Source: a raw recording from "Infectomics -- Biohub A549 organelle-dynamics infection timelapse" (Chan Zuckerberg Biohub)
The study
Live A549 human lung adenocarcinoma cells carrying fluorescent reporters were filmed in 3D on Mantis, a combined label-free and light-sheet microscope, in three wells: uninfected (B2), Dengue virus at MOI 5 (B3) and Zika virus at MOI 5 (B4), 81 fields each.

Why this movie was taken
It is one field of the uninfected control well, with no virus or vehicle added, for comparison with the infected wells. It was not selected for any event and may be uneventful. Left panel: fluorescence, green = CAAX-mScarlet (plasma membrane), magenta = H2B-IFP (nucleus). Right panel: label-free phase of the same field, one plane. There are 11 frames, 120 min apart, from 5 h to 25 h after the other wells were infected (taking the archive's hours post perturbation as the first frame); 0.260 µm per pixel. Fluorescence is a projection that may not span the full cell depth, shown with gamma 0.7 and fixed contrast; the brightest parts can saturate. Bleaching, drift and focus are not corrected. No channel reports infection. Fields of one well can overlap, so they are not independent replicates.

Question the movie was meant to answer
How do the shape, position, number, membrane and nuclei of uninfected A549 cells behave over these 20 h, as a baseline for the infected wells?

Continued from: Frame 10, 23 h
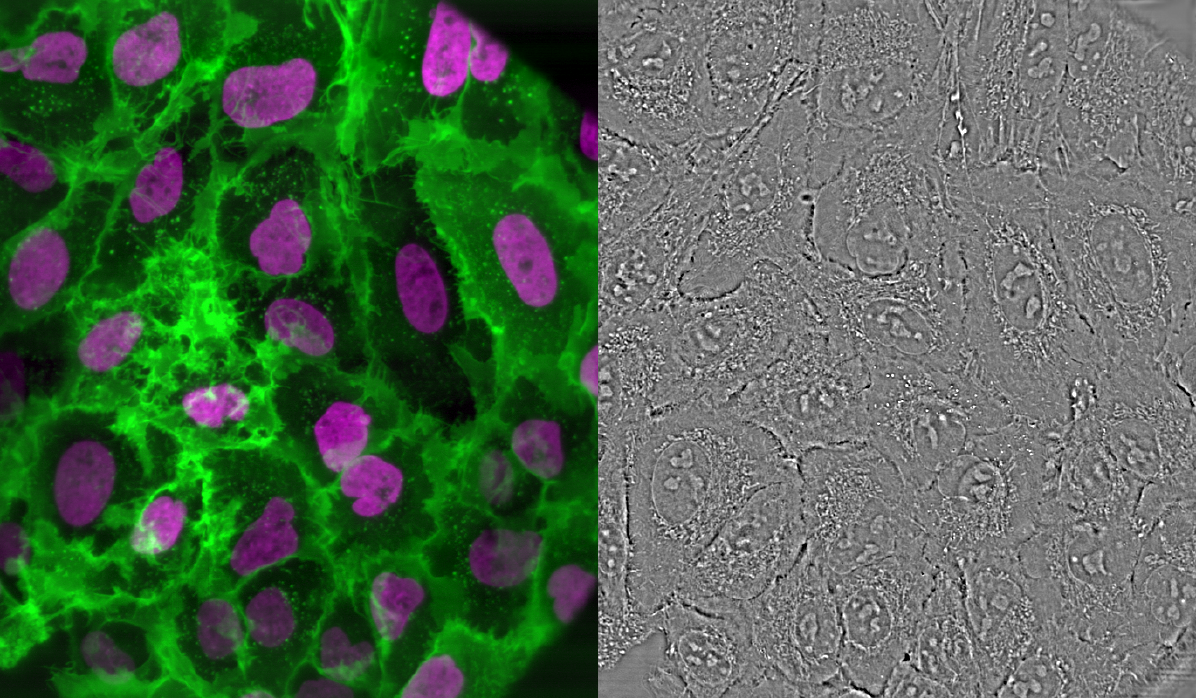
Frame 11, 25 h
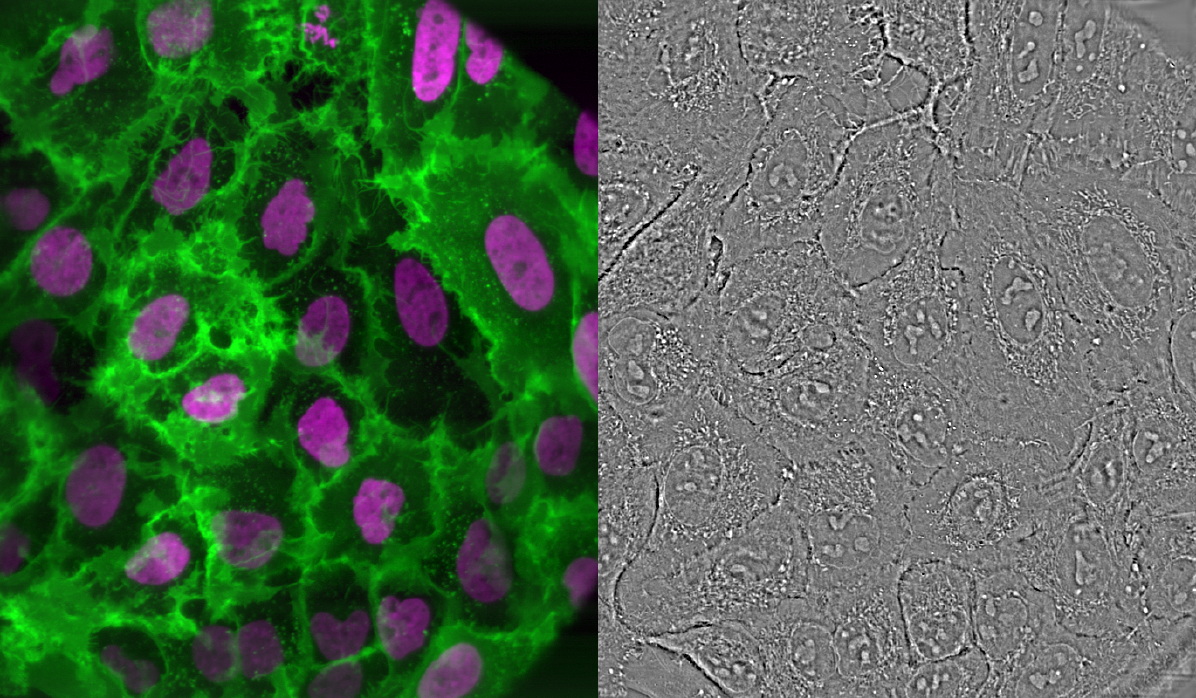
A large cell at the top of the sheet has probably entered mitosis. Its broad, oval nucleus is gone, and H2B-IFP now forms small separate clumps about 20 µm away, best read as prometaphase chromosomes only partly inside the imaged depth. Nuclear fragmentation in a dying cell remains possible, with no later frame to decide, though the body shows no blebbing. Below the clumps, the sheet has pulled open into holes with thick, phase-dense edges and fine CAAX-mScarlet fibres, as expected if the cell retracts to round up. The broad membrane strap on its flank has been replaced by a narrow, straight border.

The touching daughters on the right have now parted, from about 15 to 24 µm between nuclear centres, and the deep notch has largely smoothed. The spread cell's likely daughters have separated further, to about 44 µm, and both nuclei are rounder. The newest sisters at the lower border stay paired, and another interior nucleus remains scalloped.

In this field, then, uninfected cells keep dividing, retracting locally and resealing, so rounding, small gaps and lobed nuclei alone would not indicate infection.

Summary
A549 cells protrude into free space, hold on to neighbours and substrate, and briefly retract to divide. CAAX-mScarlet follows their membranes and H2B-IFP their chromatin. From 5 to 11 h, a very flat cell bordering a large gap reshaped its lamella and moved its nucleus gapward, while cells opposite also advanced; they met by 13 h, and the flat cell then slowed. By 15 h a slender cell stretched along what remained of the gap, under probable tension, and by 21 h most of it was filled. The first mitotic cells, two of them, appeared at 13 h. Paired nuclei point to one further division by 15 h and two more by 17 h. The spread cell probably divided between 17 and 21 h, and a cell probably in prophase at 19 h gave two nuclei by 21 h. A metaphase-like plate at 21 h gave way to two nuclei by 23 h, and another cell probably reached prometaphase at 25 h. Dividing cells drew in, opening local spaces, and daughters and neighbours then refilled the ground. Sisters variously stayed together or parted, some to 30 to 45 µm.

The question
The movie answers it partly. Visible nuclei rose from roughly 17 at 5 h to about 34 at 25 h. About eight divisions were seen or inferred, so they explain only around half of the rise, and entry from outside the field or undetected divisions must supply the rest. Cells became more crowded as the gap closed (5, 11, 15, 21 h). Membranes kept ruffling, forming fibres and exchanging contacts. Many interphase nuclei stayed oval, but lobes and notches occurred throughout, some reversibly. Mitotic rounding and post-mitotic creasing (13, 17, 21 h) are normal here. No death was identified, although the 25 h clumps are unresolved. One field, 2-h intervals and limited depth give no rates, and comparison with infection needs the other wells.

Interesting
1. Pale sectors cross several nuclei where CAAX-mScarlet overlies H2B-IFP (already at 5 h, clearest at 15, 19 and 21 h). They have spiky, lamella-like edges, continue into membrane outside the nucleus, and leave the H2B-IFP beneath little changed. Neighbours therefore probably extend over or under one another, implying incomplete contact inhibition. I am fairly confident, since nuclear-envelope folds would fit less well, but a projection cannot say which cell is on top. Mixing cells with differently coloured membranes and inspecting full z-stacks would test this.

2. The spread cell's nucleus carried a knob from 5 h to 17 h, the last frame before it rounded up, and a neighbour's knob lasted from 5 h to at least 19 h, while some other nuclei smoothed within hours. Persistent lobes may reflect lamina or chromosome-segregation defects, and transient ones mechanical load or envelope re-formation. The difference in persistence is clear, its cause a guess. Lamin imaging, rapid filming through mitosis and myosin inhibition would separate these.

3. H2B-IFP brightness differs markedly between cells and seems to follow lineage. In six likely divisions the daughters together carried about 0.8 to 1.4 times the mother's total signal, and the two dim mothers gave dim daughters. Sharing of histone already made would explain this within hours, so it does not yet show heritable expression. Confidence is moderate, since depth, overlap and DNA content also affect signal. Following lineages for a full cycle with full-depth intensity, a DNA stain and sorted clones would test it.

